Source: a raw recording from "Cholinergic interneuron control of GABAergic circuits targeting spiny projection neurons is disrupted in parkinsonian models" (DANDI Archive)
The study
Cholinergic interneurons release acetylcholine in the striatum, where it acts on GABAergic interneurons that regulate spiny projection neurons. The authors compare this circuit in healthy mice and Parkinson's-model mice.

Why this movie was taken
It is one of many repeated trials, in control and Parkinson's-model mice, imaging electrically evoked acetylcholine release. It was not picked for what it shows and may be uneventful. This is a model mouse (keyword: dopamine depletion; method not stated), mouse 2, slice 2, field 4, trial 3; a live 280 µm sagittal slice under two-photon imaging. GRAB-ACh3.0 is a membrane sensor that brightens on binding extracellular acetylcholine. Left: fluorescence, fixed contrast. Right: dF/F against the 3 s before the pulse, -20% (black) to +150% (white). The disc is 50 µm across; corners and central dot are unscanned. 160 frames, about 0.05 s apart, 0 to 8.169 s. A single electrical pulse, from a bipolar electrode outside the field, is logged at 4.95 s (about frame 97). Frames are smoothed in space and over 3 frames in time, which blurs onsets slightly; fine flicker is photon noise. Motion and bleaching are uncorrected.

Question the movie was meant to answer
Does sensor fluorescence change around the pulse, and if so when, where, by how much and for how long?

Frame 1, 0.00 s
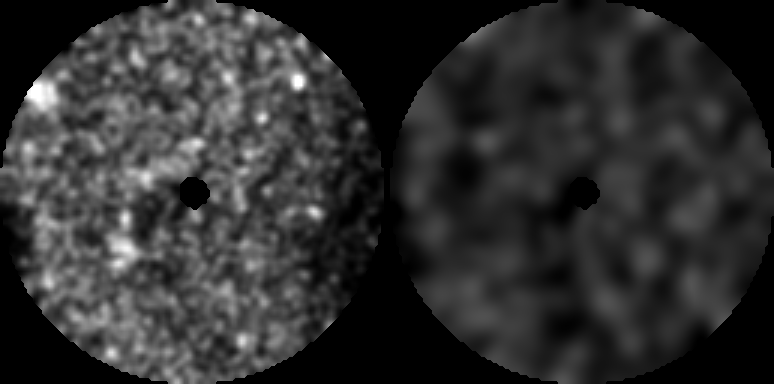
The striatal neuropil here is at rest, about five seconds before the pulse. Cholinergic interneurons are only about 1% of striatal cells, but each is estimated to bear some 500,000 axonal varicosities (PMC4204445), so a 50 µm field like this one should contain many release sites. In slices they often fire spontaneously, and acetylcholinesterase clears what they release quickly. The acetylcholine acts on muscarinic receptors and on nicotinic receptors, including those on GABAergic interneurons that control spiny projection neurons.

GRAB-ACh3.0 sits in the membranes of cells expressing it, so the grainy fluorescence is a fine mesh of sensor-bearing processes, with no clearly outlined cell body. The few brighter spots are probably denser membrane or sensor accumulations, and the dimmer areas may be somata, fibre bundles or weak expression; none of these by itself marks release.

The pulse will probably excite cholinergic axons directly, and perhaps other inputs, testing how much acetylcholine this dopamine-depleted tissue can release and how fast it is cleared. For now the field sits about 7% above its pre-pulse reference, with patches that photon noise can explain. An offset shared by the whole field could be sensor not yet bleached or a slightly higher tonic acetylcholine level; it is not a release event in itself.

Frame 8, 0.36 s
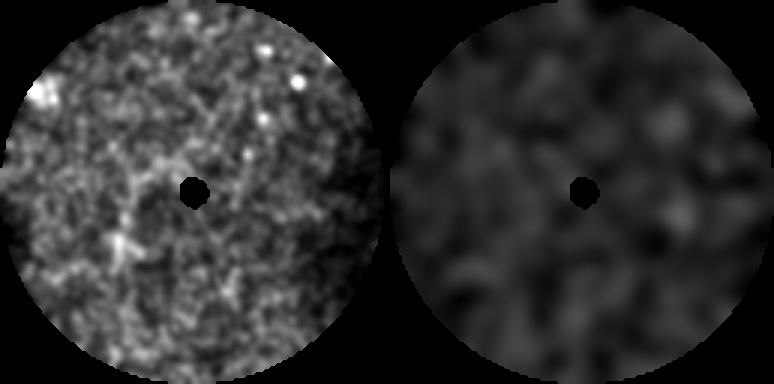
The cholinergic network still shows no release event here. The whole field stays about 6-7% above its pre-pulse reference, while small patches of dF/F come and go from frame to frame without growing, spreading or staying in one place, so they look like photon noise rather than acetylcholine reaching the sensor. Spontaneous firing may well continue, but any acetylcholine it releases is either too little, too local or too steady to stand out from this baseline.

The membranes have become easier to read. From about 0.2 s a sensor-bearing process curves around a dim, rounded area several micrometres wide beside the centre, and it stays there through 0.36 s. This qualifies my earlier remark that no cell body was outlined: the dim area is possibly a soma with little sensor inside, bordered by labelled membrane, though a vessel or fibre bundle could look similar. A compact spot in the upper neuropil also brightens while another fades, but spots this small carry few photons, and noise of that size explains the change better than local release.

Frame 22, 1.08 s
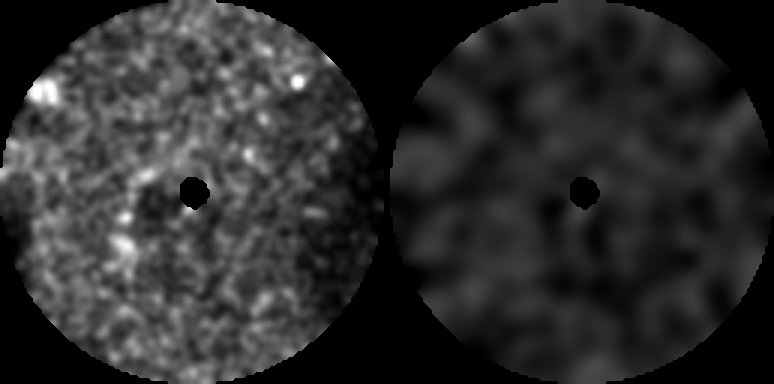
The cholinergic network stays at rest, with no release event standing out between 0.36 and 1.08 s. The faint dF/F patches beside the centre at 0.36 and 0.46 s have gone by 0.62 s, and later ones appear elsewhere, which fits photon noise. If local interneurons are firing, they are probably doing so out of step. Sparse, unsynchronised release, cleared by acetylcholinesterase and smoothed by the sensor's own unbinding, would blend into a nearly steady level rather than produce separate flashes.

The tissue as a whole is dimming slowly: mean dF/F slips from about 6% to about 4% above the pre-pulse reference. A fall in tonic acetylcholine could do this, but other recordings from this study, control and model alike, lose a similar few percent at the same stage, so bleaching or settling of the sensor under the laser is the likelier cause.

The dim area bordered by labelled membrane persists, as do the compact upper spot and the weakly labelled zone at one edge, so these are real tissue structures, although the soma identity remains a guess.

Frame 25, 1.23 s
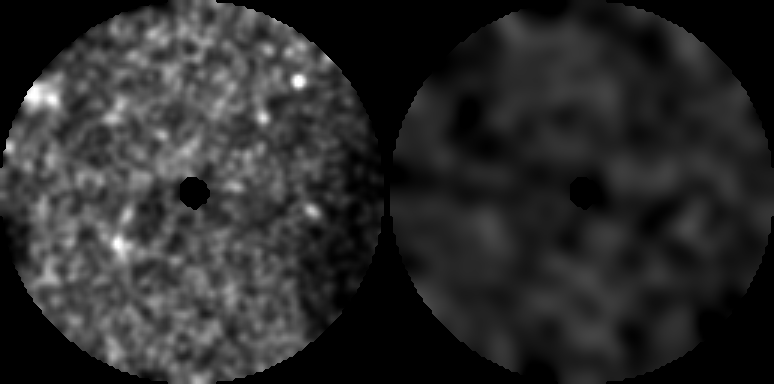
The cholinergic network still gives no detectable release event in these 0.15 s. The faint dF/F patches rearrange from frame to frame without spreading or building. Their lifetime supports reading them as noise: a patch is forgotten after two or three frames, just as long as the smoothing links neighbouring frames, whereas acetylcholine bound to the sensor should decay smoothly in place for longer than that.

The same argument covers the brief dips. One, beside the centre, deepens at 1.13 s and has nearly gone by 1.23 s, and it overlies the dim, possibly somatic area. Little sensor there means few photons, so noise can swing dF/F below baseline; a sudden local loss of acetylcholine is less likely. The compact upper spot and the small process beside the weakly labelled zone stay in place, so the tissue is holding steady. The field-wide level keeps easing down, to about 2-3% above its pre-pulse reference, as expected from bleaching.

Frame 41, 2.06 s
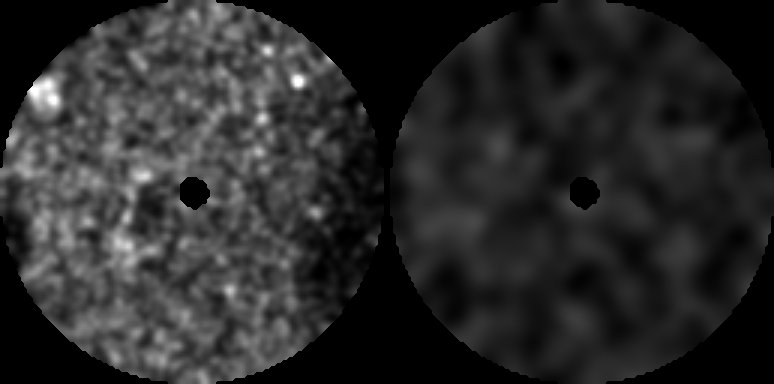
The cholinergic network remains without a detectable release event from 1.23 to 2.06 s. The dF/F patches still change shape and place between frames, and none holds and then decays as acetylcholine leaving the sensor should. The slow dimming flattens out, with mean dF/F going from about 2-3% to nearly zero.

The anatomy gains a detail. Between about 1.64 and 1.90 s a thin sensor-bearing process can be followed obliquely from the border of the dim, possibly somatic area into the upper neuropil. It may be a dendrite leaving that cell, which would modestly support the soma reading, but a neurite merely passing by would look the same. Because dF/F shows no matching rise along it, favourable photon noise explains its clearer appearance better than acetylcholine binding.

The reference window opens at about 1.95 s, so from here to the pulse dF/F must average near zero at each point. Steady tonic acetylcholine stays hidden, but a brief release event could still stand out.

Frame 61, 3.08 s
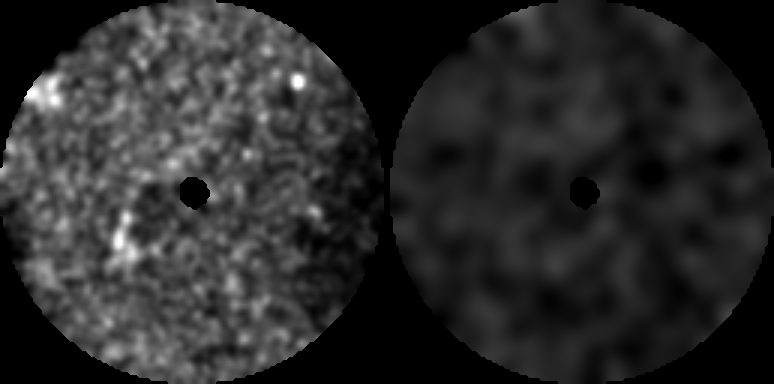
The cholinergic network stays without a detectable release event from 2.06 to 3.08 s. The strongest dF/F patch, a short streak at 2.41 s beside the weakly labelled zone, has gone by 2.57 s, and another below the centre at 2.93 s has faded by 3.08 s. Both are too brief for acetylcholine slowly leaving the sensor. Near the weakly labelled zone, the low resting fluorescence also makes photon noise a larger fraction of the signal.

No field-wide dip appears either, so there is no sign that local interneurons pause together, although a pause would be invisible if acetylcholinesterase already keeps the sensor nearly unoccupied at rest.

Sensor-bearing membrane arches clearly over the dim, possibly somatic area at 2.21 and 2.41 s, but by 3.08 s only its lower outer side stands out. With no strong matching dF/F rise there, and with the labelled structures holding their overall sharpness, photon noise is likelier than local binding.

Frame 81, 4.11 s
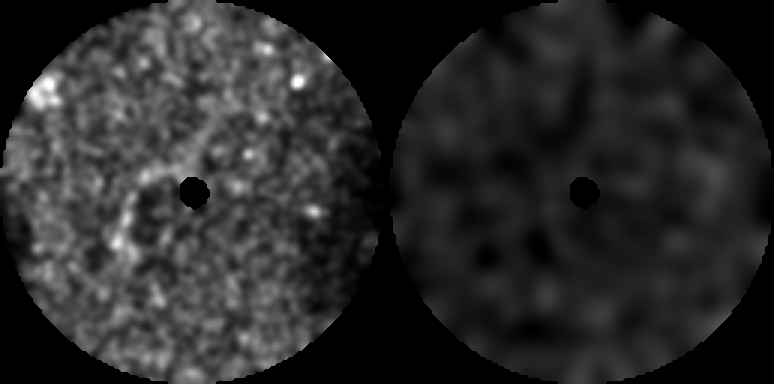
The cholinergic network still shows no detectable release event from 3.08 to 4.11 s, less than a second before the pulse. The strongest dF/F patch, at 3.96 s beside the weakly labelled zone, is only a faint trace by 4.11 s. A fall that quick, where low resting fluorescence inflates noise, fits photon noise better than acetylcholine slowly unbinding from the sensor. The field as a whole dips by 2-3% near 3.4 s and recovers by about 3.6 s. A brief shared pause in firing could do that, but control recordings wander by a similar amount, so it cannot be told from fluctuation of the recording.

The labelled border over the dim, possibly somatic area returns, partly at 3.24 s and clearly by 4.11 s, when it runs into the oblique process reaching the upper neuropil. Reappearing along the same path makes this process a real structure rather than chance noise, and modestly strengthens the reading of a soma with a dendrite, though a neurite passing over the cell remains possible. Because dF/F does not rise along it, its changing visibility probably reflects photon noise, not acetylcholine binding.

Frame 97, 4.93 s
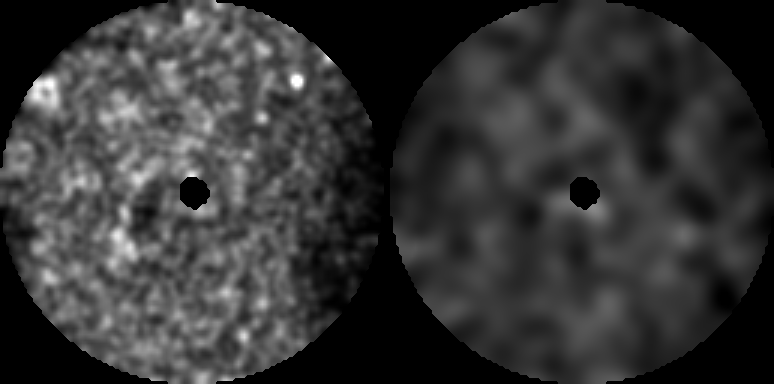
The cholinergic axons have probably just been driven to release acetylcholine together. Through 4.88 s the tissue stays at rest, with mean dF/F within about 2% of zero and only shifting noise patches, but at 4.93 s dF/F lifts across most of the field, to about 14% on average and more in a patch beside the centre. This is the first change that is broad rather than patchy. The pulse is logged at 4.95 s, and smoothing over three frames mixes in the following one, so the slight lead need not mean spontaneous release before the stimulus.

Such a wide, nearly simultaneous rise fits many release sites firing at once better than acetylcholine spreading from one source. The labelled structures stay in place, arguing against a large tissue shift. The brighter patch may be a local hot spot or noise. A spontaneous synchronous event or a brief electrical artefact is not excluded by a single frame; acetylcholine bound to the sensor should persist and decay over more frames than the smoothing spans.

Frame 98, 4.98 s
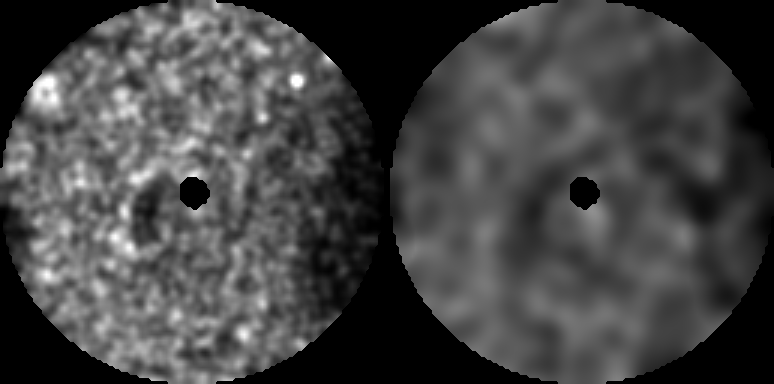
The cholinergic axons' release signal is building: between 4.93 and 4.98 s the sensor's dF/F climbs across nearly all the neuropil, from about 14% to about 30%, with patches well above that. Vesicle release probably takes only milliseconds, so the continued climb likely reflects acetylcholine spreading to and binding more sensor, plus the temporal smoothing. The gain is broad, with no front moving outward from one source, which supports many release sites firing together.

The possible soma rises far less, by roughly 5-10%, and stands out more sharply as the membrane around it brightens by about 20%, as expected where little sensor faces extracellular acetylcholine. The weakly labelled zone also lags, at about 18% in raw fluorescence, but low signal makes that figure unreliable. The patch beside the centre persists, though these frames share smoothed data, so a hot spot is still unproven. For the same reason, a brief artefact is less likely but not excluded until the signal outlasts the smoothing.

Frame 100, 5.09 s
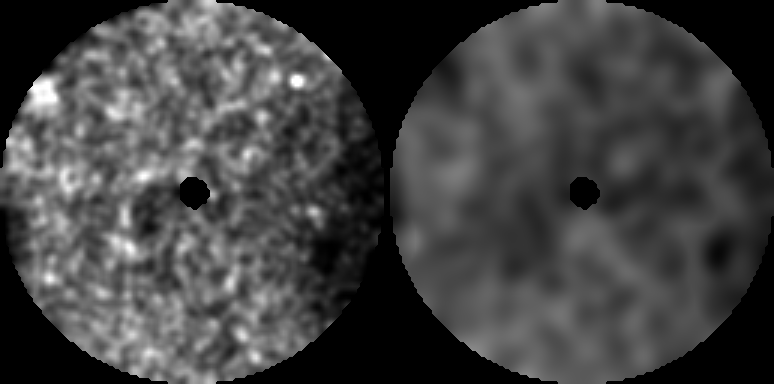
The acetylcholine signal peaks and begins to ease, while the sensor stays clearly occupied across the neuropil. Mean dF/F climbs from about 30% at 4.98 s to a peak of about 34% at 5.03 s, then slips to about 28% by 5.09 s. Release after a single pulse is probably over within milliseconds, so most of this signal is likely acetylcholine still bound to the sensor. The fall would fit acetylcholinesterase clearing the free transmitter as the sensor unbinds, but its rate cannot be judged yet.

A one-frame electrical artefact near 4.98 s would no longer contribute at 5.09 s, so that alternative is now unlikely.

The response is graded across the field: neuropil farthest from the weakly labelled zone rises by nearly 40%, and neuropil nearest to it by about 25%. Fewer active release sites or less responsive membrane on that side could both do this. The possible soma stays lower than the neighbouring neuropil, consistent with little responsive membrane there. The patch beside the centre softens, and other patches of its size are about as strong, so it is not a convincing hot spot.

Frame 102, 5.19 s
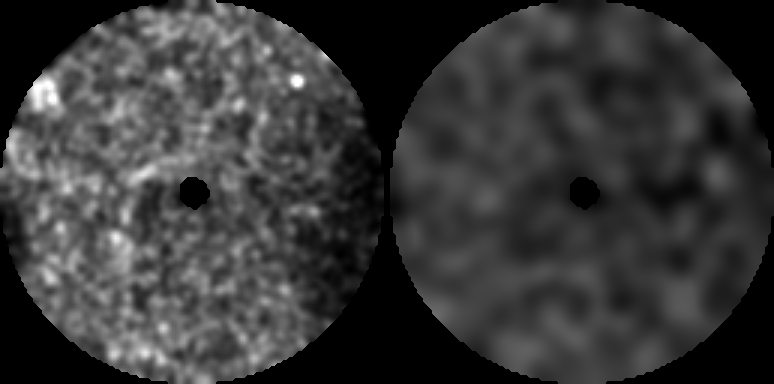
The neuropil is now clearing the evoked acetylcholine, and the sensor is losing it across the whole field. From 5.09 to 5.19 s mean dF/F falls from about 28% to about 16%, half the peak or less within 0.2 s. The three-frame smoothing is too short to explain a fall this long. It fits acetylcholinesterase removing free transmitter while bound acetylcholine leaves the sensor; in other striatal slices, inhibiting this enzyme prolongs the same sensor's signal (PMC13449880). Since unbinding adds its own delay, the free transmitter has probably fallen faster than the fluorescence.

The decline is broad, with no retreating front or region that clearly holds on, as expected if clearance is distributed throughout the tissue. Bleaching cannot explain it, because before the pulse it cost only a fraction of a percent of fluorescence over such an interval.

The patch beside the centre has faded into its surroundings, leaving nothing to mark a hot spot. Patches near or below baseline at and beside the weakly labelled zone are probably noise, rather than complete local clearance.

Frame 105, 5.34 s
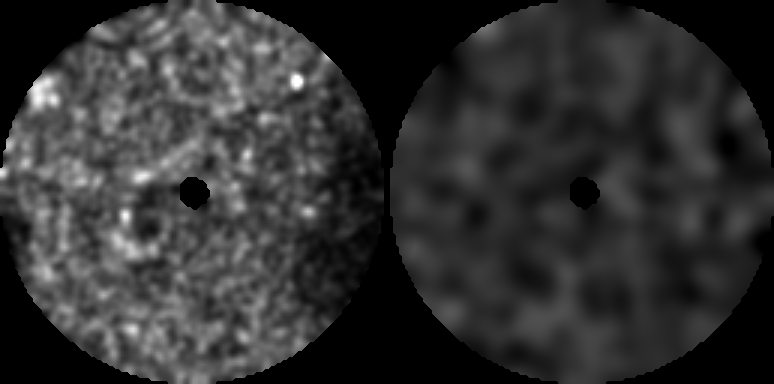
The neuropil has cleared most of the evoked acetylcholine signal, and the sensor is nearing its resting level. From 5.19 to 5.34 s mean dF/F slips from about 16% to about 9%. This is a smaller loss per frame than between 5.09 and 5.19 s, so the decline is flattening into a tail. That shape fits a single burst of release followed by acetylcholinesterase removing free transmitter, with the last bound acetylcholine leaving the sensor; nothing suggests a second wave of release. Averaged over the field the tail is still far above the noise, so its end lies ahead.

No area clearly retains acetylcholine. A streak beside the centre at 5.24 and 5.29 s has mostly broken up by 5.34 s, and those frames share smoothed data.

The border around the possible soma and its oblique process sharpen again by 5.34 s while dF/F falls. This supports the view that photon noise, rather than acetylcholine binding, governs their visibility.

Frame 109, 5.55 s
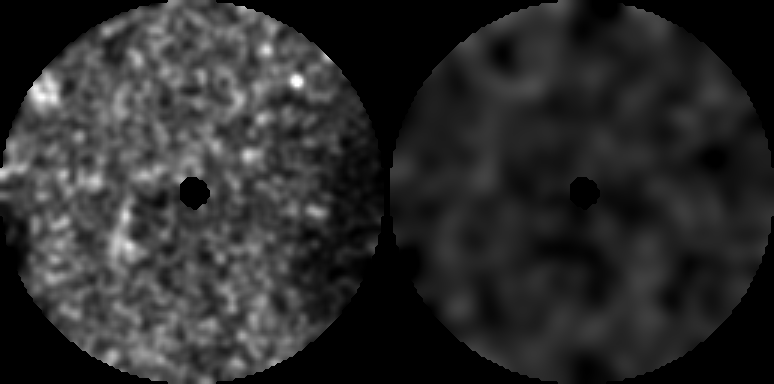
The neuropil is clearing the last of the evoked acetylcholine signal. Mean dF/F slips from about 9% at 5.34 s to about 5% at 5.45 s and 2-3% at 5.55 s. Allowing for the slow dimming seen before the pulse, 3-4% of evoked signal probably remains, so 0.6 s after the pulse the transient is nearly but not quite over. Because the sensor's own unbinding stretches this tail, free acetylcholine has probably returned to rest already, through acetylcholinesterase and diffusion.

No second rise appears, so there is no sign that the pulse set off further synchronous release. No field-wide undershoot appears either; the interneurons may be pausing after the pulse, but a small loss of tonic acetylcholine would be hidden under the tail. A streak in the lower neuropil at 5.50 s has already changed shape by 5.55 s, so it is probably noise rather than lingering transmitter.

The oblique process looks fainter again while the outer border of the possible soma stays visible, still best explained by photon noise.

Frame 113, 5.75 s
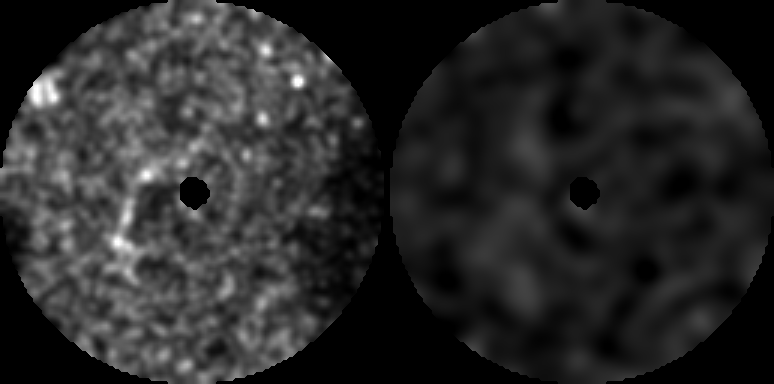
The neuropil finishes clearing the evoked acetylcholine between 5.55 and 5.75 s. Mean dF/F drops from 2-3% to below 1% at 5.60 s and about -1% at 5.75 s, the level the slow pre-pulse dimming predicts, so the detectable transient lasted about 0.7 s. Scattered patches keep changing shape. A faint one in the lower neuropil strengthens towards 5.75 s, but it is no larger than the pre-pulse noise and neighbouring frames share smoothed data.

In other work, cholinergic interneurons often pause after synchronous activation and then fire a rebound, with the pause promoted by dopamine through D2 receptors and lost in some dopamine-depleted mice (PMC12187130). Neither a sustained dip nor a second rise shows here, but this sensor could easily miss a pause, so its absence says little about the effect of dopamine depletion.

The membrane bordering the possible soma and its oblique process can be followed again at 5.65 to 5.70 s, with acetylcholine signal at baseline. That again points to photon noise rather than binding, and confirms the process as a stable structure, though still not proven to be a dendrite.

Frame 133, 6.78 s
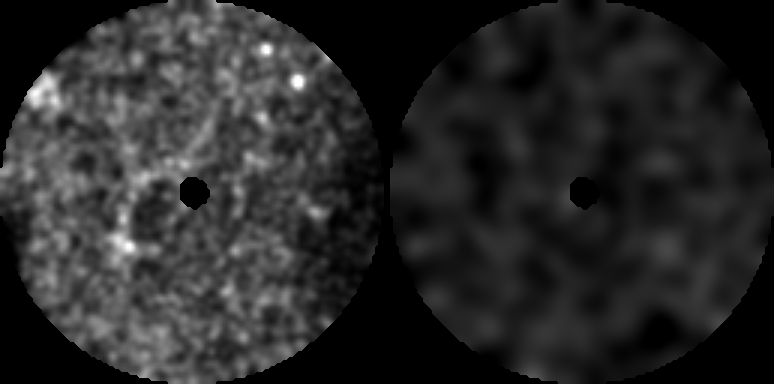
The neuropil stays at rest from 5.75 to 6.78 s, about 0.8 to 1.8 s after the pulse, with no sign of a delayed second wave of acetylcholine. Mean dF/F holds 1-2% below the reference, dipping to about -3% near 6.4 s. The faint lower patch I noted at 5.75 s does not persist in place, so it was probably noise, and later patches are just as brief. A synchronous rebound by the interneurons would most likely have fallen within or before this window; a weak or unsynchronised one could still be hidden.

The slight shortfall continues the slow dimming seen before the pulse, and control recordings show the same, so bleaching explains it without a loss of tonic acetylcholine. A shared pause worth about 1% could not be told apart from it.

Labelled membrane encloses more of the dim, possibly somatic area by 6.78 s, and the oblique process is visible again above it. The area measures only about 3-4 by 7 µm, well below the 15-25 µm of a cholinergic soma (PMC8878708). It could be the edge of a smaller neuron, but a capillary cut obliquely would suit that size as well. With dF/F flat, photon noise best explains its changing visibility.

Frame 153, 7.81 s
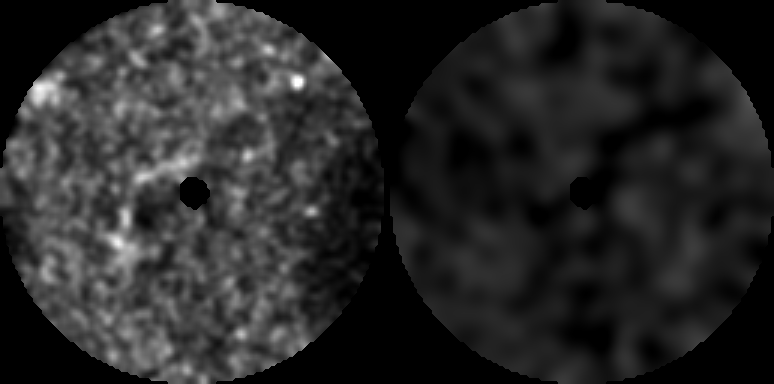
The neuropil stays at rest from 6.78 to 7.81 s, almost 3 s after the pulse, so the cholinergic axons' single evoked release still has no visible sequel. Mean dF/F remains 1-2% below the reference, in line with slow bleaching. The most noticeable patches, beside the centre at 7.45 s and near the weakly labelled zone at 7.66 s, soon fade or change shape, and none builds into the shared rise seen after the pulse. Spontaneous, unsynchronised release may continue below detection.

At 7.81 s labelled membrane again arches over the possible soma, and a second dim, rounded area stands out in the neuropil just above the centre, partly bordered by membrane. That spot has been about 30% dimmer than its surroundings since the start, so it is a lasting feature that noise has now made clearer rather than a new event. A dF/F dip crosses it, which noise explains better than local loss of acetylcholine. If this is another soma, the oblique process I read as a possible dendrite could instead be membrane running between two cells, which weakens the dendrite reading.

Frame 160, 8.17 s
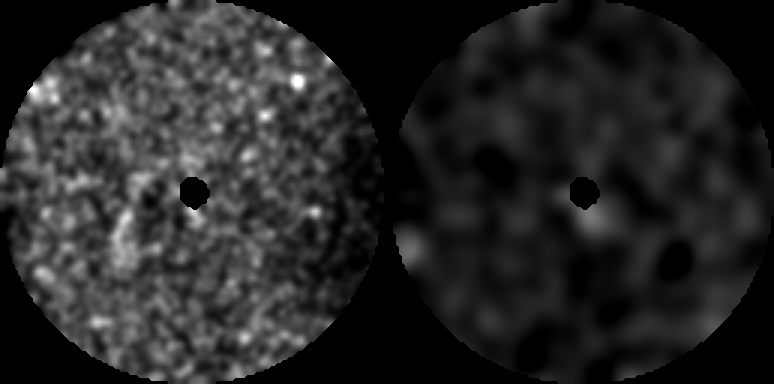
The cholinergic network ends the recording at rest, 3.2 s after the pulse, with no detectable second release. Mean dF/F ends about 3% below the reference, in line with slow bleaching. A compact patch beside the unscanned centre strengthens from 8.12 to 8.17 s, and another appears at the opposite edge from the weakly labelled zone. Local spontaneous release is possible, but deeper dips appear in the same frame, and the last frame is noisier because it has fewer neighbours to average, so noise is likelier. The movie ends before any slow sensor decay could test this.

At 8.01 s membrane rings the possible soma and the oblique process can be followed again, while the second dim area is harder to pick out after 7.86 s. Both dim areas have been there throughout, so noise governs how clearly they show, and neither can be named as a soma; the dendrite reading stays open.

Overall, this dopamine-depleted tissue still released acetylcholine broadly on demand and cleared it within about 0.7 s. One trial cannot show whether that release or clearance is altered.

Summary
Cholinergic interneurons reach spiny projection neurons partly through GABAergic interneurons, using densely branched axons. Acetylcholinesterase limits how long their acetylcholine acts. In this dopamine-depleted slice, GRAB-ACh3.0 reported no release event from 0 to 4.88 s, so any spontaneous release was too small, too local or too steady to see. The whole field dimmed by about 7% over the first 2 s and slowly afterwards; control recordings do the same, so this is probably bleaching.

The pulse, logged at 4.95 s, probably made many axon sites release together. The sensor brightened across most of the neuropil, to about 14% dF/F at 4.93 s (an apparent lead within the smoothing), 30% at 4.98 s and a peak of 34% at 5.03 s. Acetylcholine was then cleared and left the sensor: dF/F was 28% at 5.09 s, 16% at 5.19 s, 9% at 5.34 s, 5% at 5.45 s and 2-3% at 5.55 s, reaching the drifting baseline by about 5.65-5.75 s. No field-wide second rise followed, and no dip beyond the slow dimming. A dim, membrane-bordered area, possibly a small soma or a vessel, and an oblique process beside it persisted throughout; their changing visibility is explained by photon noise.

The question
Yes: sensor fluorescence rises with the pulse. The movie answers this clearly for one trial. The rise is broad, starts at 4.93-4.98 s, peaks at about 34% at 5.03 s, halves by about 5.19 s and lasts about 0.7 s. It is weaker over the dim area and in and near the weakly labelled zone. The frame at 5.03 s shows the response, those at 5.09-5.55 s its decay, and 5.75 s its end; 1.95-4.88 s and 5.8-8.17 s are the quiet comparison. Smoothing blurs onset and peak. The movie cannot show which axons the pulse excited, or whether dopamine depletion changed the response: single trials from two control fields peaked at about 12% and 35%, and three other model fields at about 87-100%, so fields differ too much for one to decide.

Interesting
1. The signal decays with a time constant of about 0.2 s, as in the control trials. This sets an upper limit on how long free acetylcholine lasts, because sensor unbinding is included. Clearance by acetylcholinesterase may be faster still. Confidence is moderate; fit unsmoothed traces with and without an acetylcholinesterase inhibitor, which prolongs this sensor's signal in other striatal slices (PMC13449880).

2. The response is graded, from nearly 40% in the neuropil farthest from the weakly labelled zone to about 25% nearest it. Release sites may be sparser there, or axons less well excited, but background light in dimmer tissue would also lower dF/F. Confidence is low to moderate. Average trials, move the electrode, and saturate the sensor with acetylcholine. A patch beside the unscanned centre at 4.98 s is no stronger than the scatter elsewhere, so it is not good evidence for a hot spot.

3. The weakly labelled zone itself rises only about 20%, against about 37% in the remaining neuropil. It could be a fibre bundle with few cholinergic terminals, but low sensor signal makes its dF/F unreliable and the dF/F display damps dim areas. Confidence is low; stain for the vesicular acetylcholine transporter and myelin, and saturate the sensor with acetylcholine.

